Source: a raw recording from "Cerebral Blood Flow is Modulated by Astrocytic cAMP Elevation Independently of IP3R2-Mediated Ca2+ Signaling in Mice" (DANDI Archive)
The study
Astrocytes wrap the brain's blood vessels. The authors ask whether a rise in astrocyte cAMP changes vessel diameter, and whether that needs calcium release through the IP3 receptor type 2 (IP3R2). bPAC, a bacterial enzyme that makes cAMP under blue light, was expressed in mouse cortical astrocytes by AAV. Other recordings, including wild-type, startle and whisker stimulation, serve as comparisons.

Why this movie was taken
It is an IP3R2-knockout recording with bPAC (female, 14 weeks, awake). Somatosensory cortex is seen from above with a one-photon macroscope. Left: fluorescence of a red astrocyte calcium indicator, brighter when calcium rises; vessels are dark, single cells not resolved. Right: smoothed change from the first 14 s, mid-grey none, white brighter, black dimmer, range ±20%. Blue light is on from 14.2 to 15.2 s; the even flash then is light leaking into the camera. The clip is an excerpt, 0 to 89.4 s, 150 frames 0.6 s apart, each averaging 3 raw frames. Blood volume, movement and bleaching also change brightness; motion and bleaching are not corrected. Scale not recorded.

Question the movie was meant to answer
Without IP3R2, does brightness over tissue or vessels, or vessel width, change after the blue-light pulse, and if so when, where and in which direction?

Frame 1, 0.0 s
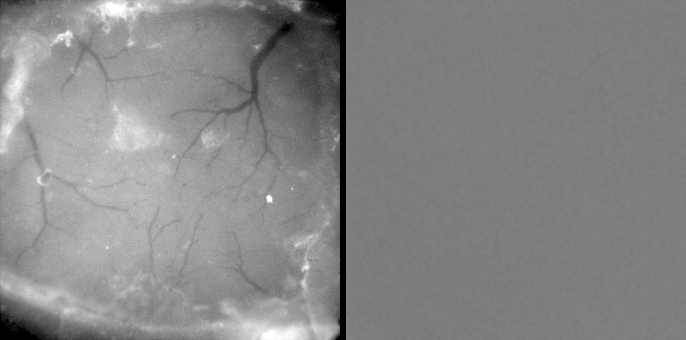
Astrocytes tile this patch of awake mouse somatosensory cortex and press their endfeet against its vessels, where they can influence the smooth muscle and pericytes that set vessel diameter. The indicator glow between the vessels is the pooled calcium signal of many astrocytes. The branching surface vessels stand out dark because blood carries no indicator and absorbs light; their tapering trees cannot be assigned to arteries or veins with certainty from this view.

In normal astrocytes, Gq-coupled receptors, such as those for noradrenaline, generate IP3, which opens IP3R2 and releases calcium from the endoplasmic reticulum. These cells lack that main release route, although calcium entry across the membrane and other stores remain possible. The experiment will bypass receptors: blue light will drive bPAC to make cAMP directly, testing whether cAMP still moves calcium or vessel calibre without IP3R2.

For now no light has been given, and the cortex is at rest. The change map is nearly uniform mid-grey, including the enlarged region, so no local calcium rise or blood-volume shift stands out from baseline. The unevenness of the raw fluorescence, with bright patches and margins, probably reflects indicator expression, overlying tissue and illumination more than differences in calcium.

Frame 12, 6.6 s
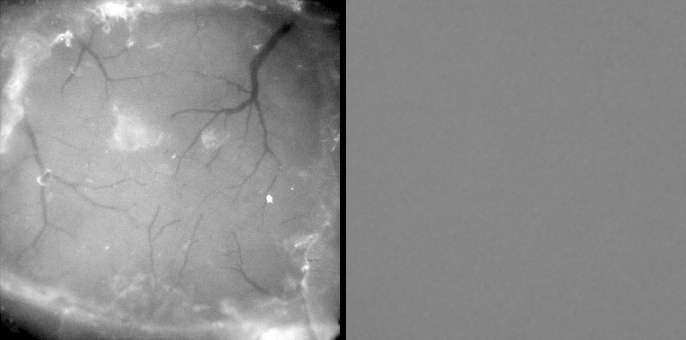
The astrocyte network stays close to its resting calcium level through these first seconds, and the vessels hold their calibre as far as this view can resolve. The pooled signal drifts up slowly, from about 0.7% below baseline at 1.2 s to 0.9% above it at 6.6 s, with no patch or front of astrocytes leading. The drift is a little stronger over the tissue than over the lower-left window margin, so illumination alone does not fully explain it; a slow swing in blood volume or in resting calcium is as likely.

In awake wild-type mice, startle or locomotion can release noradrenaline and trigger widespread astrocyte calcium rises through IP3R2. None appears here, but with no known arousal event in this interval the quiet cannot be credited to the knockout. It does provide a baseline for judging the coming cAMP pulse: unprompted drift of about 1% is normal in this cortex, and small local signals would be lost in the pooled fluorescence.

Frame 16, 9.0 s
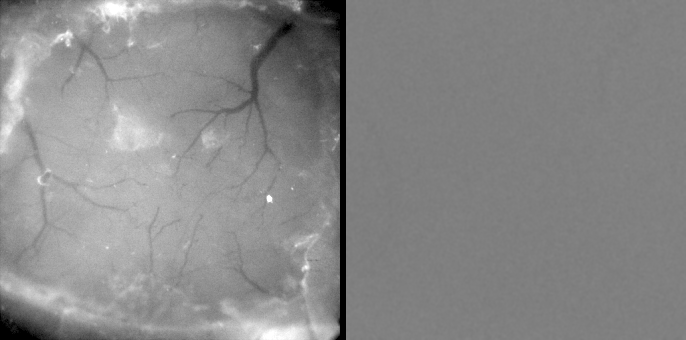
The astrocytes stay at rest with no stimulus yet given: the pooled signal slips from 0.9% above baseline back to it by 9.0 s, evenly, without a patch or wave that would mark calcium rising in one group of cells.

The structured event is vascular. Around 7.8 to 8.4 s the largest vessel tree shows as a dark trace in the change map, and the left-hand tree and several finer vessels darken with it. Their contrast against the tissue rises by roughly 5 to 10% and has about halved again by 9.0 s, while no vessel measurably widens. The brain does not shift detectably at this time, so movement in the plane is an unlikely cause. More blood absorbing light is likelier, and in awake mice surface vessels are known to fluctuate spontaneously (PMC12361817 describes vasomotion at 0.05 to 0.25 Hz).

Without a width change I would not call it a dilation. It does show that brief vessel darkening across the whole window occurs without cAMP stimulation, so a response to the pulse must be larger or longer lasting.

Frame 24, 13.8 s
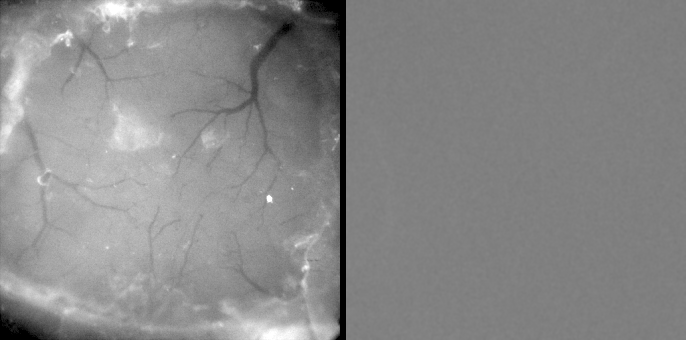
The astrocytes remain at rest up to this last frame before the blue light: no patch of tissue brightens or dims by more than about half a percent. The vessels complete a small spontaneous swing. After darkening at 7.8 to 8.4 s they turn slightly lighter than their baseline from 10.2 s, with about 5% less contrast, most plainly along the trunk of the largest tree around 10.8 s. They stay slightly low to 13.8 s without a measurable change in width. This fits a little less absorbing blood after a little more, and it sets the size of vascular fluctuation to expect without stimulation.

The flat tissue signal means stable calcium, not low calcium: the map is referenced to these same 14 s, so a steady elevation would be invisible. Likewise, any cAMP that bPAC makes in darkness, known to be low though enough to raise resting cAMP in some cells (PMC8522238), would be part of the baseline. The coming pulse therefore tests a rise in cAMP above whatever tone these astrocytes already have.

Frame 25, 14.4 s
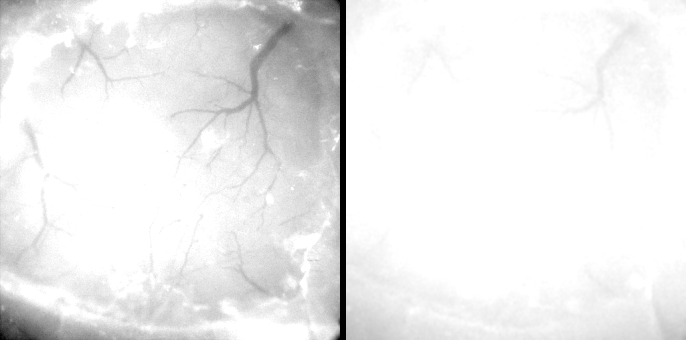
The blue light is now on, so bPAC in the astrocytes should be starting to convert ATP to cAMP, bypassing the receptors and IP3. Its flavin-binding domain is known to switch on quickly under light and to relax over seconds to tens of seconds, so cAMP should keep building after the one-second pulse ends. Neither cAMP nor its main target, protein kinase A, is visible here.

The jump to near-white within one frame is blue light leaking into the camera, and it hides any calcium change. The glare is strongest over the tissue left of centre, so astrocytes there may be receiving the most light, although tissue scatter and saturation also shape it.

Vessels look less bright than the tissue in the change map, probably because blood absorbs the blue light, so this is not dilation. The trunk of the largest tree keeps its width, while finer vessels in the brightest zone are washed out. The response can only be judged after the light goes off.

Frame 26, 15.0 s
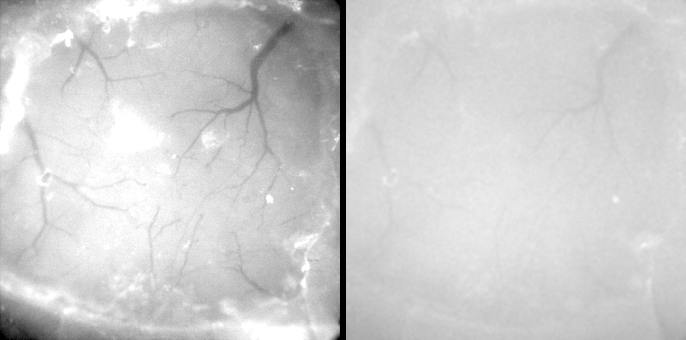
The astrocytes are probably near the end of their direct light drive: the pulse stops at 15.2 s, within the span this frame averages. bPAC should stay partly active afterwards, so cAMP is probably still rising.

The fall from near-white to a pale, fairly even grey over the tissue is the light leak shrinking, not calcium falling. What remains, about 14% above baseline, is most simply explained by the frame mixing lit and unlit moments; a calcium rise beneath it cannot be excluded. The remaining leak is broad and still strongest somewhat left of centre, in keeping with the stronger light there at 14.4 s, but the difference across the tissue is modest, so astrocytes throughout the window were probably stimulated.

The fine vessels re-emerge from the glare, and the larger trunks keep their width in the raw view. Their faint darkness in the change map still fits blood absorbing the blue light. No vascular response is visible yet, and smooth muscle usually needs longer to change calibre.

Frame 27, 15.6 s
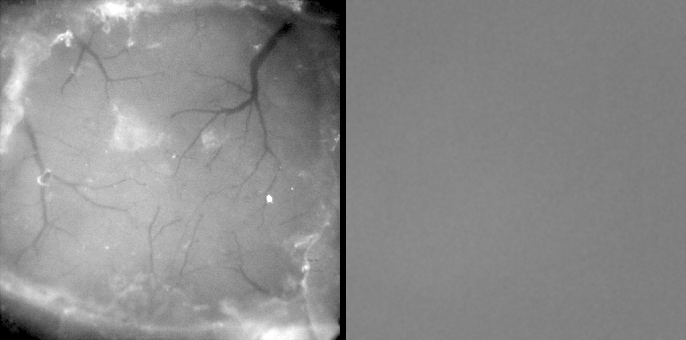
With the blue light off, the astrocytes' signal drops almost to its starting level, while the cAMP made by bPAC is probably still high or rising. The change map falls from pale to near mid-grey within one frame. Astrocyte calcium transients usually take seconds to decay, so this confirms that the flash was light leak and argues against a large calcium rise having built up beneath it.

The return is not complete everywhere. The left and lower-left tissue stays about 1 to 1.4% above baseline while the right side is back at zero. No such gradient appeared before the pulse, when the tissue rose and fell evenly, so it may be the beginning of a response in the astrocytes toward the more strongly lit side. Blue light can also brighten some red calcium indicators directly, and that residue would be largest now.

The vessel traces vanish from the map together with the flash, and the trunks keep their width in the raw view. This supports absorption of blue light by blood over dilation, which would not reverse so abruptly. Only now is the view clear enough to follow the cells' own signal.

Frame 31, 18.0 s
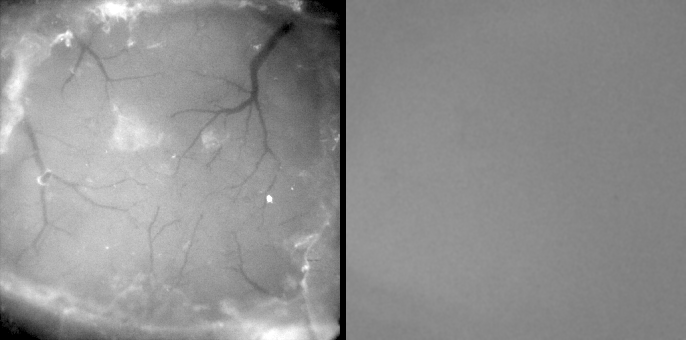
The astrocytes show a real, broad brightening in the three seconds after the pulse, as bPAC-made cAMP probably continues to act. The left and lower-left tissue climbs steadily to about 3% above baseline by 18.0 s and the tissue as a whole to 1.6%, while the lower-left window margin lags at about 1% and the right side stays near 0.5%. Nothing before the pulse exceeded 0.9% or had this outline, so this is no longer flicker.

If it is calcium, it has to come from a route other than IP3R2, such as entry across the membrane or other stores. Blue light can directly brighten some red indicators, but in R-GECO1 that effect halves within about a second (PMC3586699), so it should peak at the flash and fade, whereas this signal grows. Less absorbing blood in the microvessels could contribute. The vessels leave no clear trace in the map at 18.0 s and keep their width, so no vascular response is resolved.

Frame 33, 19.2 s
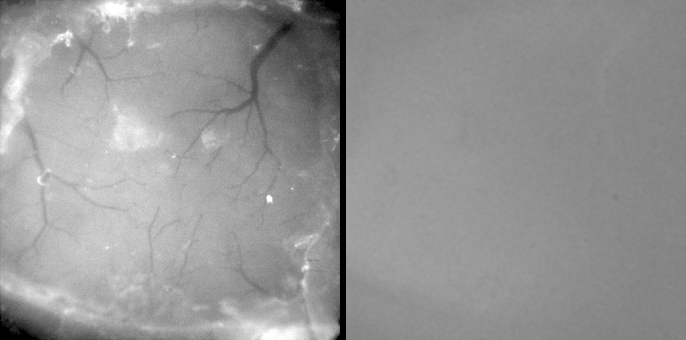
The astrocytes' brightening strengthens about four seconds after the pulse, with a possible vascular component. From 18.0 to 19.2 s the left and lower-left tissue climbs from about 3% to 4.4% above baseline and the whole tissue reaches 2.8%, while the right side lags near 1%. That is several times any drift before the light. The bright window margin and a few small bright structures in the tissue stay darker than their surroundings. A change in illumination should scale them all alike, so the gain comes from the indicator-filled tissue, through calcium, less blood absorption, or both. Directly light-activated indicator should have relaxed by now.

The trunk of the largest tree and its descending branch emerge as a light trace, with roughly 5 to 9% less contrast. That direction fits less blood absorbing light, as in slight constriction, and not dilation. However, the vessels varied about as much before the pulse, no trunk narrows measurably, and a barely detectable brain shift accompanies the trace, so constriction remains a guess.

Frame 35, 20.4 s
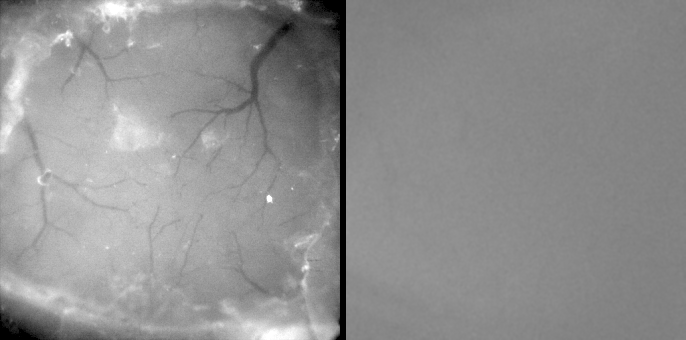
The astrocytes' signal is falling about five seconds after the pulse instead of building into a larger or sustained calcium rise. The left and lower-left tissue drops stepwise from 4.4% at 19.2 s to 2.7% at 20.4 s, and the whole tissue from 2.8% to 1.5%. Its outline against the lower-left margin softens but does not vanish. The light trace along the largest vessel trunk is still present at 19.8 s and nearly gone by 20.4 s, with no measurable change in width.

The rise and fall is therefore a transient of several seconds. bPAC-made cAMP is probably still raised: in neurons, currents gated by bPAC's cAMP took about 10 s to halve (PMC8522238). If cAMP started the rise, it did not hold calcium up, and fast extrusion or buffering could end it first.

Tissue and vessel signals fade together, so a passing fall in blood volume could contribute. Chance is a poor explanation: a brightening of this kind follows the same pulse in a wild-type recording and in three other knockout recordings. It is evoked by the light pulse, though whether through cAMP, or through the light itself, this recording cannot say.

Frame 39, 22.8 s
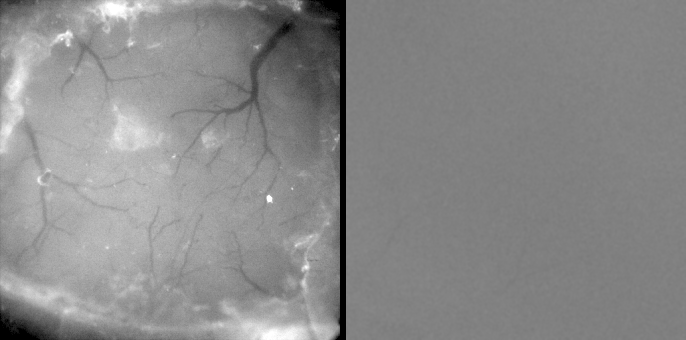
The astrocytes' transient has now run its course: the left and lower-left tissue falls from 2.7% at 20.4 s to about 0.3% at 22.8 s, and its contrast with the lower-left margin disappears. The whole brightening has lasted about seven seconds from the end of the pulse. bPAC-made cAMP is probably still raised, so if cAMP caused the rise, it did not sustain it. No second calcium rise follows.

The trunk of the largest tree stays faintly light until 22.2 s. As the tissue settles, a few thin vessels show as dark traces by 22.8 s: one near the lower branches of the left-hand tree, hinted at by 22.2 s, and one among the fine vessels at the lower centre. More blood in them would absorb more light, which fits slight dilation and could also help dim the tissue. A small focus shift could do the same, and no trunk changes width. I would call this a possible onset only, to be judged by whether it persists and spreads.

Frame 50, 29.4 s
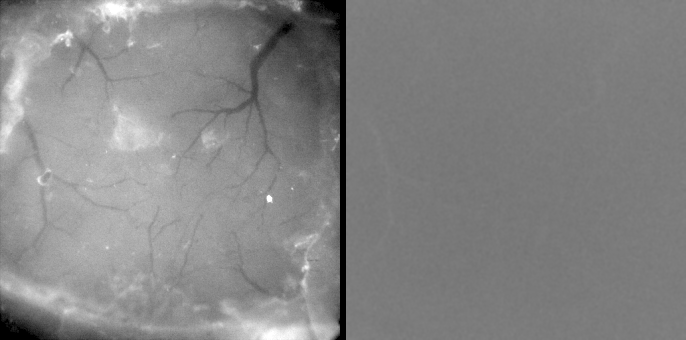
The astrocytes show no second calcium rise between 8 and 14 s after the pulse. Instead, their pooled signal drifts down to about 1% below baseline, most clearly over central and lower tissue. A small fall in calcium, more blood in the microvessels and indicator bleaching could all do this.

The thin dark vessel traces at 22.8 s are gone by 24.0 s, so no dilation developed from them. The vessels now swing the other way: both main trees show a light trace at 24.0 s, again at 27.0 s, weaker at 28.2 s, and by 29.4 s the left-hand trunk and its branches stand out with about 12% less contrast than at rest. Less absorbing blood would fit slight constriction, but no vessel narrows by more than a few percent and the brain does not shift detectably.

Because the traces come and go every few seconds, a spontaneous vascular swing is as likely as a delayed cAMP effect, unless they persist.

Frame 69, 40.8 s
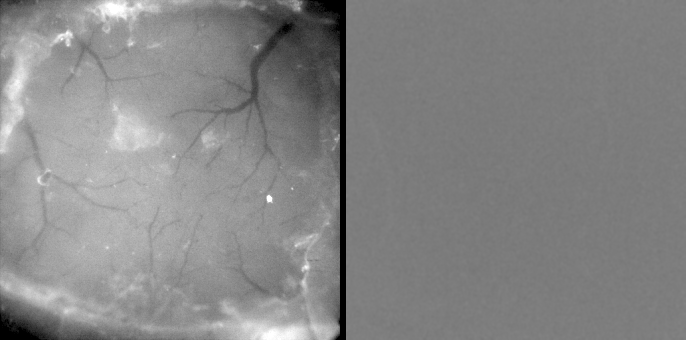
The vessels pass through a clear pale phase and then settle, while the astrocytes stay within about 1% of baseline from 14 to 26 s after the pulse. At 30.0 s all the visible trees lighten together, losing about 12% of their contrast, more than any swing before the pulse; they are back to normal by 31.8 s. No brain shift accompanies it, so a brief loss of absorbing blood is the likeliest cause. It lasts too short a time to be a sustained cAMP-driven constriction. A weaker light trace of the left-hand tree returns at 40.8 s.

One stretch of the largest trunk measures about 3 to 4% narrower around 36 s, but the neighbouring stretch does not follow, so it is not a response of the whole vessel.

The pooled signal wavers, lighter at 30.6 and 39.0 s and about 1% low at 33.0 and 37.8 s. Bleaching should only dim it, so small blood-volume fluctuations fit better. By now bPAC is probably relaxing and phosphodiesterases are breaking down its cAMP, making a late onset less likely. The absence of a second, slower calcium rise fits loss of store release through IP3R2, but does not prove it.

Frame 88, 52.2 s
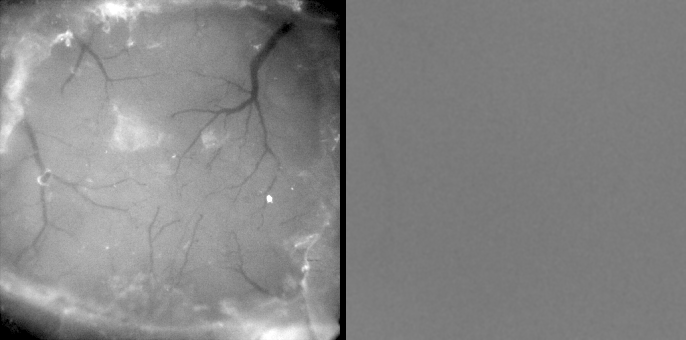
The astrocytes remain near baseline from about 26 to 37 s after the pulse, with no delayed calcium rise, while the vessels keep fluctuating. The pooled signal wavers by about 1%, slightly high at 42.6 and 48.6 to 50.4 s and slightly low at 45.0 and 52.2 s. These shifts are broad and reverse within seconds, so blood-volume or illumination fluctuations are likelier than calcium waves.

The largest trunk shows a distinct light trace at 42.0 s, together with other trees and fine vessels, and again at 45.6 to 46.2 s and 49.2 to 50.4 s, each time losing some 6 to 10% of its contrast. Between these moments it returns to about normal. At 52.2 s the direction reverses, and the left-hand tree is darker by about 7%. No vessel measurably widens or narrows with these swings and the brain does not shift, so slightly more or less absorbing blood is the simplest reading.

Vascular swings of this size so long after the pulse mean that light traces near the pulse cannot be assigned to cAMP. The tissue shows nothing comparable to its brightening at 16.8 to 19.2 s.

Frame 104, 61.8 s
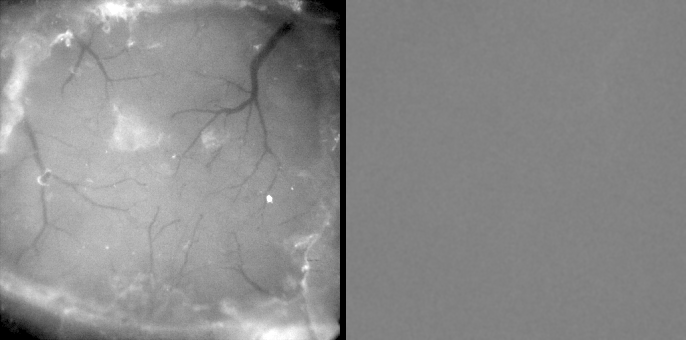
The astrocytes stay at their resting level from about 37 to 47 s after the pulse, with no late calcium rise and no lasting vessel change. The pooled signal is slightly high at 56.4 to 57.6 and 61.8 s and about 1% low at 52.8 and 60.0 s, across the whole tissue. No patch or travelling front marks a group of astrocytes responding together.

The vessels alternate. The left-hand tree's darkening at 52.2 s gives way to a light trace in both main trees by 54.0 s, the left-hand trunk is dark again at 57.0 to 57.6 s, and the largest trunk is faintly light at 61.2 to 61.8 s. Each swing is roughly 5 to 9% in contrast and lasts one to two seconds, and no brain shift accompanies it, so small spontaneous changes in the blood the vessels hold explain it better than a cAMP effect.

The signal's return to slightly above baseline at 61.8 s also suggests little net bleaching, so a slow calcium change of several percent is unlikely to be hidden beneath it, unless opposing drifts cancel.

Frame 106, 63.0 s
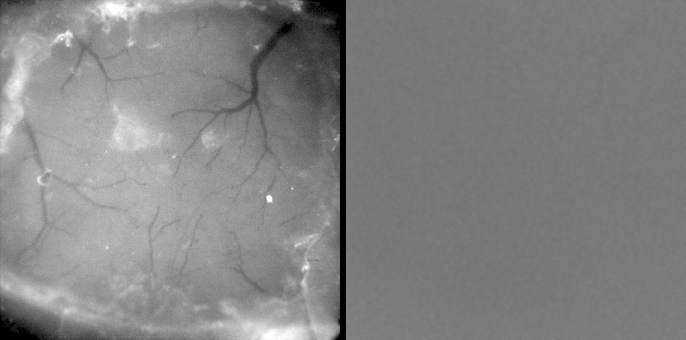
The astrocytes' pooled signal dips rather than rises about 48 s after the pulse, falling over 1.2 s from about 0.5% above baseline to 1% below it. The dip covers most of the tissue, but the lower-left window margin dims much less, so a uniform loss of illumination does not explain it.

The vessels point to blood. As the tissue dims, both main trees and the fine vessels turn darker in the change map, gaining about 5% contrast, as they should if more absorbing blood fills the surface and microvessels together. The position of the brain does not change detectably, so a sideways shift is an unlikely cause. No trunk widens; one stretch of the largest trunk even measures slightly narrower, so I would not call this a dilation of that vessel. A fall in calcium could contribute but is not needed.

A brief blood-volume swing is therefore the likeliest reading. So late a change is hard to link to bPAC's cAMP, and its persistence remains to be seen.

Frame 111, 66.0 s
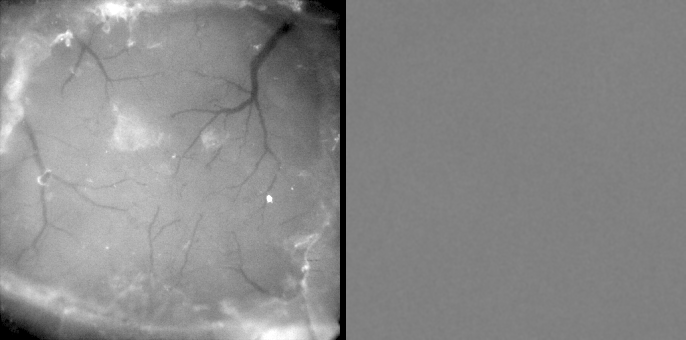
The astrocytes' pooled signal recovers from its dip within about three seconds, so the dip was brief and not the start of a lasting fall in calcium. The tissue stays about 1% low through 63.6 s, lightens from 64.2 to 64.8 s and, after a slight hesitation, is marginally above baseline by 66.0 s. As it recovers, its contrast with the lower-left margin fades, and no patch or front of astrocytes leads the way.

The vessels lose their extra darkness at the same time, becoming slightly pale at 64.8 s and normal by 66.0 s, without a brain shift. Tissue and vessel signals reversing together fit a short blood-volume swing better than an astrocyte response. A small calcium dip cannot be excluded.

At about 51 s after the pulse, this excursion is probably spontaneous. At 1% it is well under half the size of the brightening at 16.8 to 19.2 s, opposite in direction and even across the tissue, so it does not serve as an example of that earlier event arising by chance.

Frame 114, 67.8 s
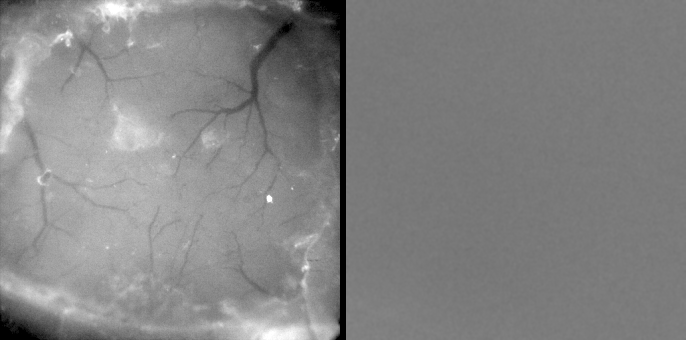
The astrocytes' pooled signal dips again about 52 s after the pulse, so the recovery at 66.0 s did not last. The tissue holds just above baseline through 66.6 s, then falls over the next two frames to about 1% below. The lower-left margin again dims less than the tissue, as in the dip at 63.0 s, and no patch or front of astrocytes leads the change.

The left-hand tree turns dark first, gaining about 6 to 9% contrast at 66.6 to 67.2 s, and is fading back by 67.8 s as the surrounding tissue darkens. More blood in this vessel, followed by more in the microvessels, would produce this order. The brain does not shift and no vessel visibly widens.

Two similar dips within about five seconds, each with darker vessels, suggest spontaneous blood-volume swings rather than falling calcium or a late cAMP effect. Bleaching would not allow the recovery between them.

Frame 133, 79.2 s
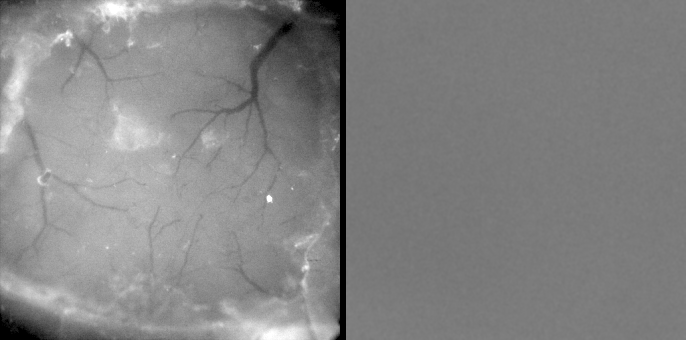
The astrocytes' pooled signal recovers from the second dip and then sags again, with no calcium rise or lasting vessel change 53 to 64 s after the pulse. The tissue returns to about baseline by 71.4 s, dips to about 1.2% low at 75.0 s, recovers at 76.2 s and is again 1.2% low at 77.4 s, somewhat more over the left and lower-left tissue; it is still nearly 1% low at 79.2 s. No front of dimming travels through the tissue.

The vessels keep wavering without changing width: the left-hand tree is slightly pale around 69 to 71 s and again at 78.0 s, while the largest trunk is faintly dark at 77.4 to 78.0 s. The two trees moving in opposite directions argues against one change of focus or illumination and fits local shifts in blood content.

The repeated small dips look like the ordinary fluctuation of this cortex. Slight bleaching could now contribute to the low average level, but not to the recoveries at 71.4 and 76.2 s. By now bPAC's cAMP has probably largely been cleared, making a late response unlikely.

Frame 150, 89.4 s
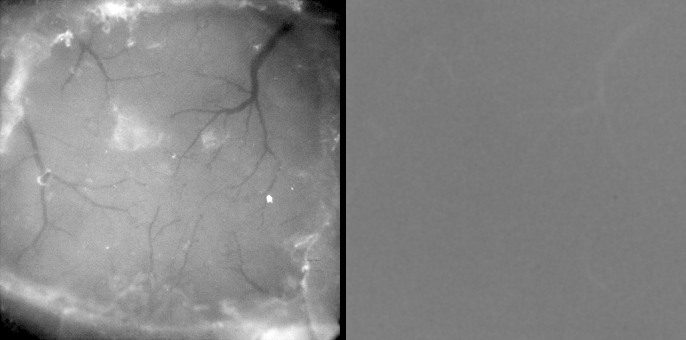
The surface vessels turn pale together in the last two to three seconds, while the astrocytes' pooled signal sits steadily about 0.9% below baseline, with no calcium rise 64 to 74 s after the pulse. At 84.0 s the left-hand tree is dark and the largest and upper-left trees light, and both traces have nearly faded by 85.2 s. From 87.0 s light traces outline the largest tree, the upper-left tree and a lower-right vessel, which lose about 10 to 15% of their contrast and keep most of that loss to 89.4 s; the left-hand tree joins only briefly.

Less absorbing blood would lighten vessels this way. Their measured widths stay within about 3%, so any constriction is below what this view resolves. The brain makes its largest shift of the clip at 85.8 s, when a bright spot in the tissue leaves a paired dark and light speck. The shift is tiny and mostly reversed before the vessels are palest, so movement may have accompanied the change, as in a small arousal, more than produced it.

The clip thus ends with no late calcium rise and no sustained calibre response. The light-evoked signal remains the brief brightening in the seconds after the pulse.

